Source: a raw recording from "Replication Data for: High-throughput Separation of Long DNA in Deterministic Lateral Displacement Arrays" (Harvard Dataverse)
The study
The authors drive purified, stained DNA of different lengths by pressure through a PDMS micropillar array (deterministic lateral displacement) designed to sort by size, and test how flow speed and concentration affect its path. There are no cells or enzymes; transport is passive.

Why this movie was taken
It is one of four 100x close-ups at single-molecule dilution, at 3.5, 20, 100 and 500 mbar, made to view individual molecules. Here phage T4 DNA (166 kbp, 0.01 µg/mL, 5x TE with 3% beta-mercaptoethanol) is run at 100 mbar, mean speed in the gaps about 690 µm/s, left to right. Grey is widefield fluorescence of YOYO-stained DNA; pillars are unstained (pitch about 18 µm, gaps 2.8 µm). Single panel, about 82 x 9 µm at an inferred 0.16 µm/pixel; records disagree on its place in the array. Frames are listed as 6.1 ms apart, exposure 4.4 ms, so flow covers about 4 µm per frame and moving DNA is blurred. Excerpt, 29.91 to 33.56 s of 60 s, chosen for most passing DNA; smoothed, fixed contrast. Flow start is unknown.

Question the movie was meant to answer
What shapes do single long DNA molecules have as they pass through the array at this flow speed?

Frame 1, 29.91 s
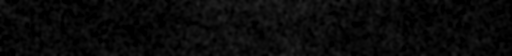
The system is a dilute solution of phage T4 genomes, each one 166 kbp double helix made visible by intercalated YOYO, pushed passively between PDMS pillars. At rest, thermal motion folds such a molecule into a loose random coil roughly 2 to 3 µm across, though its contour is nearly 60 µm, longer still with dye bound. Flow competes with this entropic recoil. From other work, T4 DNA in watery buffer should take on the order of a second to relax, while the velocity gradients in a 2.8 µm gap at this speed are probably hundreds per second. The flow should therefore deform the coils far faster than they can recover, and a molecule may also snag and drape around a pillar. The sorting principle treats DNA as a particle of definite size, so the experiment asks whether passing molecules are compact coils, stretched threads or something in between.

At this moment no T4 molecule can be identified in the field: there is no compact spot or continuous strand, as expected at 0.01 µg/mL, where molecules arrive singly and cross quickly. A very faint, broad glow about 20 µm wide lies over the middle of the field, probably light from DNA out of focus or just outside the strip. No DNA is visibly held on a pillar, and this frame alone cannot show that the buffer is flowing.

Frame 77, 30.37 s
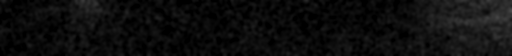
DNA-bound YOYO signal now reaches the array as a diffuse glow, most of it taking on the shape of the pores between pillars. The glow brightens in one pore for about 0.2 s while its centre creeps only about 1 µm. It then crosses to the next pore, about 17 µm downstream, in under 0.1 s, filling a four-pointed pore by 30.29 s before it reaches the downstream end; a fainter glow then appears upstream. Its movement is continuous, so this is one source carried with the flow, lingering in pores and hurrying through gaps.

The bright pore is about 8 µm across with concave, pillar-shaped edges, so its outline reports the space between pillars rather than a T4 coil or stretched thread. The likeliest source is DNA out of focus or just outside the strip, its light spread and bent by the PDMS. The 3.5 mbar recording of the same DNA shows similar four-pointed glows with curved edges beside sharply focused molecules. At gap speed, a molecule would cross the whole field in roughly 0.12 s, so this DNA is probably in slower fluid. Molecular shape remains unresolved.

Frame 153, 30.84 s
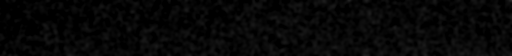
The flow carries one patch of DNA signal through the array and clears it. The earlier downstream glow has left by 30.45 s, while the upstream glow brightens in its pore. The signal then moves without a break through successive pores, about 22 and then 30 µm per 0.08 s (roughly 280 and 390 µm/s), and is gone by about 30.72 s, so this is a single passage. Its average pace is below gap speed because it slows in each wide pore, and it may also lie in slower fluid near the channel floor or roof.

The thin curved bands fit pillar edges. They bend one way as the glow enters a pore and the mirror-image way as it approaches the next pillar, and they recur about one pitch apart. Pillar walls refracting light from out-of-focus DNA are therefore the likeliest cause, rather than a molecule stretched along a wall. Nothing remains at 30.84 s, so no DNA stayed visibly hooked, and coil shape is still unresolved.

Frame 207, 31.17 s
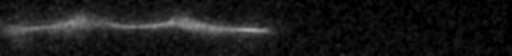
A T4 molecule now enters already stretched into a long thread, the first clear molecular shape here. The array is empty through 31.06 s. By 31.11 s about 11 µm of strand has entered, and by 31.17 s its leading tip is about 43 µm in, an advance near 590 µm/s. That is close to gap speed and faster than the earlier glow, which probably travelled in slower fluid away from the focal plane.

The visible strand, about 43 µm less 2–3 µm of motion blur, is more than ten times the resting coil and roughly 60% of a dyed contour, if it is one molecule; two joined or overlapping are possible. Its signal fades near the upstream edge, so the tail may just be entering.

The thread bends at crests about 15 µm apart, near the pillar pitch, so it probably follows streamlines around pillars. Its broader, hazier stretches at the crests could be slack where flow slows, sideways motion blur or defocus. Its steady advance argues against snagging.

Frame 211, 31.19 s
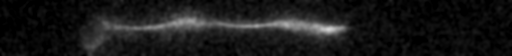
The T4 thread keeps sliding downstream while its leading end bunches and re-stretches, probably because the flow slows where the channel widens. Its bends and hazy swellings stay in nearly the same places, about 16 µm apart, as DNA moves through them. This supports the earlier reading that pillars set its path. Between 31.17 and 31.18 s the tip's advance falls from about 3.7 to 2 µm per frame, and it broadens into a bright knob. By 31.19 s it has jumped about 4 µm and tapered again, as expected on entering a faster gap. The tip slowed in the same way in the two pores upstream, so the lattice sets this rhythm; reduced motion blur could add to the knob's brightness.

The trailing end is now inside the field, leaving a main strand roughly 40 µm long. A faint limb about 4 µm long bends sideways from it, perhaps slack tail or DNA rounding a pillar. It moves downstream too, so firm hooking is unlikely, but it reaches the strip's edge and may hide more length or a second molecule.

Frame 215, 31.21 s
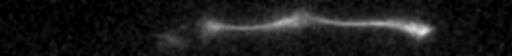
The T4 thread stretches and bunches locally as it slides through alternating fast and slow stretches of flow, without snagging. Its tip first shoots ahead about 5.5 µm in one frame, drawn thin, then slows to about 2.5 µm per frame and thickens into a bright head. About 30 µm upstream, near two pillar pitches, the rear of the main strand gathers into a swelling roughly 7 µm long, then narrows as it moves on. The bends stay in place meanwhile, so DNA probably piles up where pores widen and is pulled taut through gaps. The main strand shortens only slightly, to about 37 µm.

The faint limb follows downstream and leaves the strip's edge. A thin, dim link to the main strand appears briefly at 31.20 s, favouring one molecule's trailing segment, which would make the whole about 42–46 µm long. The link then fades, so a second molecule or broken fragment remains possible.

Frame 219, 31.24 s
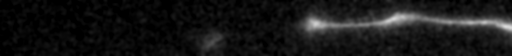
The T4 thread advances one full pillar period and its rear end repeats its shape, so the array is deforming the molecule cyclically. The tail was a compact knob at 31.21 s. It is drawn to a thin point at 31.22 s, then gathers into a swelling about 8 µm long at the next crest, and by 31.24 s is again a compact knob about 16–17 µm farther on, near 670 µm/s. The thread holds 36–38 µm until its tip leaves the field, so widening pores probably only rearrange slack, with too little time for the coil to relax.

Both ends jump nearly 6 µm in the same frame, as expected for ends about two pitches apart entering fast gaps together; the faint limb makes no such jump, which argues against uneven timing.

That limb drifts at only about 270–300 µm/s, and its separation widens from about 5 to 14 µm with no visible link, so it is now apart from the thread. It carries only about 5–8% of the thread's light, too little for a second T4 genome. It is therefore probably a short fragment in slower fluid, perhaps a piece shed from the tail, though an out-of-view connection remains possible.

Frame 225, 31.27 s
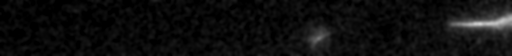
The T4 thread's rear end goes through a second stretch-and-bunch cycle, confirming that the pillar lattice sets this rhythm. The knobbed tail is drawn to a point by 31.25 s, covering over 5 µm per frame. It then gathers into a swelling about 6–7 µm long and becomes a knob again about 17 µm downstream, near 680 µm/s, before tapering once more. The part in view stays taut, so the molecule is probably leaving extended, with only its slack redistributed.

The dim companion also cycles. It flattens into a streak about 4–5 µm long where it moves fastest, partly motion blur, compacts to about 3 µm where it slows, and regains its oblique shape one pitch on. Over this full period it averages about 470 µm/s, so the slower pace before mainly sampled a slow phase. It still falls behind, from about 14 to 21 µm, with no visible link. A short fragment on a slower streamline remains likeliest. Both speed up together while they are about one pitch apart, as expected when each enters a gap at the same moment.

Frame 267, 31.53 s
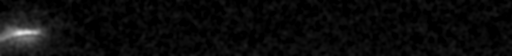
The T4 thread and its dim companion have both been carried out of the field, and new DNA is arriving. By 31.32 s the thread is gone. The companion has moved about 17 µm, nearly one pitch, at roughly 390 µm/s, and again appears as an oblique streak about 4 µm long, so the lattice still sets its shape. At 31.36 s it reaches the downstream edge as a brighter, rounder spot. This is probably bunching in slow fluid with less motion blur, since its total light stays steady at about 7% of the thread's as it changes shape. It stays much slower than the thread and no link shows, which supports a separate short fragment.

The empty views from 31.40 to 31.49 s show no DNA left hooked on a pillar. At 31.53 s another molecule enters, with a bright, gently bent leading strand about 7 µm in view, more than motion blur alone should give. It is therefore probably already stretched by upstream pillars. The haze around it may be slack or out-of-focus DNA, and its full length is still hidden upstream.

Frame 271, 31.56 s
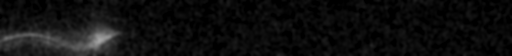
This second T4 molecule enters as a slack-rich leading head trailing a taut strand, and the pore ahead reshapes the head. The bright streak I called a stretched leading strand at 31.53 s now looks mainly like this head, drawn out in a fast gap. As the flow widens, the head slows from about 4 to 2 µm per frame, shortens and spreads sideways into a dimmer cloud roughly 4–5 µm across. Fluid that brakes along the flow must spread across it, so loops of slack DNA probably fan out; defocus could add haze. By 31.56 s the head tapers to a point, probably being drawn toward the next gap.

Behind it, a thin, dimmer strand lengthens in view and bends while its crest stays nearly fixed, so DNA slides along a pillar-set path. Uneven stretching like this, with a compact end on an extended strand, is known from DNA in extensional flow. About 20 µm is visible, but the tail remains hidden upstream.

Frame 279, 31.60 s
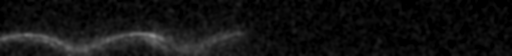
The second T4 molecule keeps feeding into the array as a taut, wavy thread while its slack head thins out. The head is first drawn narrow in a gap, covering nearly 5 µm in one frame by 31.57 s. It then slows to about 2 µm per frame and fans into a dim cloud roughly 4–5 µm across, before tapering again one pitch on. This repeats the earlier cycle, but the light in the leading 5 µm falls by more than half while the light in view keeps rising. Its loops are therefore probably being pulled out into strand; spreading alone would keep that light, though some may be lost to defocus.

About 39 µm is now in view and the tail is still upstream, so this molecule is at least as extended as the first, if it is one molecule. Crests stay fixed about 17 µm apart, matching the pillar pitch. Haze and a faint parallel line beneath the second crest may be a fold, or blur. The last advance is only about 1.5 µm, as the tip slows after its gap.

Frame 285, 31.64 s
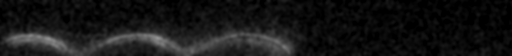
The second T4 molecule is now almost entirely in view, a thread draped over three successive crests, and it slows sharply without being held. Its leading end advances only about 8 µm in some 0.04 s, near 220 µm/s, where it crossed the equivalent part of the previous pore in about two frames, near 600 µm/s. A bright patch on the second crest creeps downstream too, so much of the molecule is slow. It may have drifted into slower fluid near a wall, or be dragging on pillars. By 31.64 s the trailing end seems to slide into view, which argues against a firm hook upstream.

The thread is thus about 46 µm long, roughly two-thirds of a dyed contour, although the tip meets the strip's edge and may continue. Its total light is about 85% of the first thread's, so both are probably of similar genome length and little of this one is hidden. Near the tip, the strand splits into two lines about 1 µm apart around 31.63 s, probably a folded-back loop, though refraction or sideways blur could mimic it. The thick, bright tail probably holds slack.

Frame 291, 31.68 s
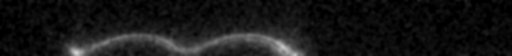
The second T4 molecule keeps moving as its rear catches up with a nearly stationary front, so the DNA is mainly bunching up. Its trailing end advances about 10 µm in 0.04 s, roughly 270 µm/s and slowest near the end, while the leading end shifts only about 2 µm along the strip's lower edge. The visible thread falls from about 46 to 38–39 µm, yet the total light in view stays constant within a few percent, so little DNA has left the strip. The front is entering the lower corner of the pore behind the third pillar, where slow fluid probably brakes it; friction or draping on the pillar could also contribute, since the visible tail lags well behind gap speed.

The tail first shows two parallel lines under 1 µm apart, then gathers into a knob 2–3 µm across, which favours a folded or slack end. The downstream flank of the last crest brightens, suggesting slack collects there too. The middle strand stays taut.

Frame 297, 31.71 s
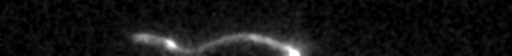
The second T4 molecule is now collapsing onto its stalled front, its rear moving in faster than its leading DNA moves on. The trailing end advances about 10 µm while the front stays within about 1 µm, so the visible thread shortens from about 37 to 27 µm. From 31.70 s the front brightens into a clump 2–3 µm across that creeps downstream at only about 0.5 µm per frame. The thread loses about a quarter of its length but only about a seventh of its measured light, part of that loss being display clipping of the clump. This favours real bunching over slipping out of view, though some DNA may be leaving beyond the strip's edge. The clump probably sits in slow fluid behind the third pillar, or drags on it; a firm hook is not shown.

The tail knob is first drawn thin, then the end broadens and speeds up from about 1.3 to 2.4 µm per frame. A new bright knot about 9 µm ahead moves at only about 1.2 µm per frame, so the rear gains on it, probably gathering slack into a fold. The strand between knot and front remains thin, so compaction is local rather than uniform recoil.

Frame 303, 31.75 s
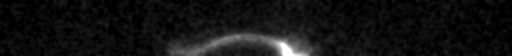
The second T4 molecule keeps reeling its rear into the stalled front, shortening from about 27 to 22 µm in view. The trailing end advances about 6 µm but slows from 2 to roughly 0.6 µm per frame, while the front creeps only about 1.5 µm. A new knot condenses downstream of the fixed crest, travels about 1 µm per frame and merges with the front clump by 31.75 s. Slack is therefore moving along the taut arch and piling up, probably in slow fluid behind the third pillar. The light in view also falls by about a tenth, so some DNA is probably leaving beyond the strip's edge, although clipping of the bright clump hides part of the count.

The upstream knot I read as gathering slack is instead drawn out by 31.73 s. At the same time, the tail opens into a rounded loop with two lines about 1 µm apart, strengthening the case for a folded, hairpin-like end. Its strands then fan apart and dim, probably as the pore widens, though defocus may contribute. This is still local bunching, not uniform recoil.

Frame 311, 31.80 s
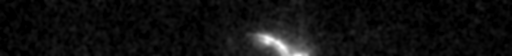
The second T4 molecule is now passing its front out of view while its rear closes in as a thickening fold. The trailing end advances about 13 µm in some 0.05 s, roughly 260 µm/s on average, speeding up from about 1 to 2.5 µm per frame as it nears the gap at the crest. The front haze hardly moves, so the visible span falls from about 22–24 to 11 µm. Meanwhile the bright front clump sinks across the strip's lower edge until only a sliver remains, and the light in view drops to about 60% of its fullest value. It is therefore creeping around the third pillar, into the slow space before the next one, rather than staying put. My earlier preference for bunching over slipping out needs softening: both now contribute.

The fanned tail first narrows and follows the fixed arc, probably as it is drawn toward the crest. From 31.78 s the shortening strand brightens and shows two lines under about 1 µm apart, which suggests slack gathering in a hairpin-like end, though better focus could add brightness. Nothing shows a firm hook.

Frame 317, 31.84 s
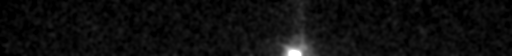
The second T4 molecule's rear end now packs into a compact, very bright clump and nearly stalls as the last of its front leaves view. The trailing end advances about 5 µm in 0.04 s, mostly in the first two steps of about 1.6 µm, and ends at roughly 0.3 µm per frame, or 50 µm/s. The two-line fold thickens and shortens from about 10 µm to a clump 2–3 µm wide, cut by the strip's lower edge. This strengthens the case for real folding, though less motion blur and better focus could add brightness.

That width resembles a resting coil, but spontaneous relaxation should take far longer. Braking flow is therefore the likelier cause: the clump lies in the lower corner of the pore behind the third pillar, probably a near-stagnant pocket before the next pillar in the row. The clump still creeps toward the edge, so it is not fully arrested; a temporary snag is possible but nothing requires it. DNA already beyond the edge could still be extended.

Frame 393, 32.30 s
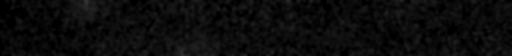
The second T4 molecule clears the field, so its stall behind the third pillar was temporary or moved out of view. Its bright clump is gone by 31.91 s; even at its earlier creep of about 50 µm/s it would have drifted 3–4 µm and left the strip, so no sudden release is needed. A faint glow and a narrow streak at a fixed position linger, weaken by 31.99 s and are lost by 32.07 s. This is probably light from DNA just beyond the strip, bent by a pillar edge, suggesting that it lingered nearby for up to about 0.15 s before moving off. A permanent hook out of view would probably keep glowing, though bleaching or fading focus cannot be excluded.

From about 32.09 s, new DNA passes out of focus or beside the strip. One dim haze enters upstream and moves without a break through about 22 µm by 32.19 s to 31 µm by 32.28 s, roughly 100–150 µm/s, then fades at the strip's lower edge. Slow fluid near the channel floor or roof could explain this pace. A second faint patch brightens upstream, at the strip's upper edge, by 32.30 s; neither shows a shape.

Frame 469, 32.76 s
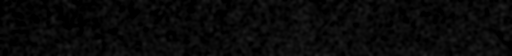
The flow carries one faint, out-of-focus patch of DNA through the array and clears it. The upstream patch from 32.30 s lingers in its pore and then moves without a break, about 13 µm farther on at each of the next two views, then 15 µm and finally about 26 µm. That gives roughly 165–190 µm/s rising to about 335 µm/s. The other patch fades at the lower edge by about 32.38 s and probably left the strip or went out of focus; the two were present together, so they are separate DNA sources.

The moving haze is about 7–8 µm wide and shows no strand, so defocus probably sets its size and it does not reveal whether the molecule is coiled or stretched. Its slow pace fits fluid near the channel floor or roof, and the late speed-up could mean drift into faster fluid. From 32.68 s no DNA is visible, so none remains detectably hooked here.

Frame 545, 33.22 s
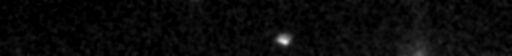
After a faint blurred patch passes, the array carries a third DNA signal through in cyclically changing shapes: a bright knot 2–3 µm wide within a broader haze at 32.91 s, an arc of roughly 11–13 µm at 32.99 and 33.07 s, and finally a knot at the strip's lower edge. The signal moves without a break, so one piece of DNA is drawn out in each gap and bunched in each pore, about 17 µm apart. At full view it carries only about a quarter of the light of the long T4 threads, so it is probably a shorter molecule, its 11–13 µm arc already well extended. Its advance falls from about 340 to 220 and then 110 µm/s. It then creeps out over the lower edge of a pore for nearly 0.1 s, leaving only a dim glow by 33.22 s, probably in the slow space between two pillars.

Another molecule enters at 33.14 s and covers about 38 µm in 0.07 s, near 510 µm/s. It alternates between a 2.5 µm spot in pores and a 4 µm streak in gaps. Motion blur explains most of the streak, but two parallel lines about 1 µm apart also show, so it has two parts side by side. It carries only about 5% of a long thread's light and is therefore probably a short fragment rather than a coiled T4 genome.

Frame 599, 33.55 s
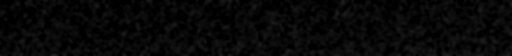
The flow carries two short pieces of DNA through, bunching them in pores and drawing them out in gaps. The 2.5 µm knot spreads into two lobes about 1 µm apart near 33.27 s. The pair turns as it moves on and is the bright clump at the strip's lower edge at 33.33 s. Because the doublet persists and rotates, two folded parts or two small pieces travelling together fit better than refraction. Its pace falls to about 250 and then 90 µm/s, and it leaves over the lower edge by about 33.36 s, probably into the slow space between pillars.

A second signal comes in over the upper edge from 33.27 s and becomes a bright rear knob with a dimmer leading limb. It bunches again at the edge at 33.39 s, then repeats the knob-and-limb shape about 16–17 µm on, consistent with the pillar lattice. It is a 7 µm streak at 33.45 s and a 6 µm one at 33.50 s, averaging near 310 µm/s, longer than motion blur should give. It carries only about 11–13% of a long T4 thread's light, matching a contour of very roughly 7–9 µm, so these gaps may stretch it nearly straight. Neither piece is likely to be a compact T4 genome. The empty field at 33.55 s argues against lasting visible hooking.

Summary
Pressure-driven flow carries DNA between pillars, stretching it in fast gaps (the first thread's ends reach roughly 850–950 µm/s) and bunching it where pores widen (about 350–500 µm/s). Relaxation probably takes about a second, so molecules can keep their extension from one pillar to the next.

Early signals (29.9–30.7 s) were diffuse, probably out-of-focus DNA lighting whole pores. From 31.10 to 31.3 s a thread crossed at roughly 600–700 µm/s, about 36–40 µm long, its ends tapering and bunching once per pillar period. A dim companion with only about 7% of its light followed more slowly.

A second molecule entered at 31.53 s with a slack head on a taut strand, and about 46 µm was in view by 31.64 s. Its front then stalled in a pore and crept out of the strip while its rear folded up, reaching a compact clump by 31.84 s that was gone by 31.91 s. Fainter or shorter DNA followed until about 33.5 s. The field was empty by 33.55 s, so no DNA remained visibly hooked.

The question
The movie answers this partly. At 100 mbar, the two brightest molecules, with similar total light, are long threads bent along the pillar lattice, not coils (31.17–31.27 and 31.56–31.68 s). Their visible spans of about 36–46 µm are well over ten times a resting coil and more than half a dyed contour. They carry knobs, fanned slack and probable folds, and the second becomes compact (31.75–31.84 s). The 2–3 µm knots, short streaks and arcs (32.91–33.50 s) carry only about 5–30% of a thread's light, so they are probably shorter DNA and should not be counted as compact T4. They too are drawn out in gaps and bunched in pores. Motion blur, defocus, display clipping, the narrow strip and an excerpt chosen for passing DNA prevent typical lengths or shape frequencies from being measured.

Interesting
First, the thread's rear repeats its knob, taper and swelling about every 17 µm (31.21–31.27 s), and shorter DNA cycles at the same pitch. The lattice probably redistributes slack without letting the molecule relax. I am fairly confident; stroboscopic imaging with pillars visible, at several pitches and viscosities, would test it.

Second, the second molecule's rear shows paired lines and then packs into a clump (31.70–31.84 s). Its total light held steady while it first shortened (31.64–31.68 s), so this began as real bunching; by 31.80 s about 40% of the light had left view. Two later signals also slowed at the same corner of a pore and left there (33.1–33.36 s), which favours a slow pocket between pillars over a snag. This could be a hairpin forming behind a braked front. I am moderately confident of folding, much less of snagging. End-labelled DNA in a wider, faster view would test it.

Third, the companion and most later DNA are too dim to be whole T4 genomes. Genomes broken by handling or flow, or short DNA in the sample, could explain this; one piece may even have come off the first thread's tail (31.18–31.21 s). I am fairly confident that they are short, with uneven dye and lost out-of-focus light as caveats, but not of their origin. Pulsed-field gels before and after a run, with total fluorescence per molecule, could distinguish these.

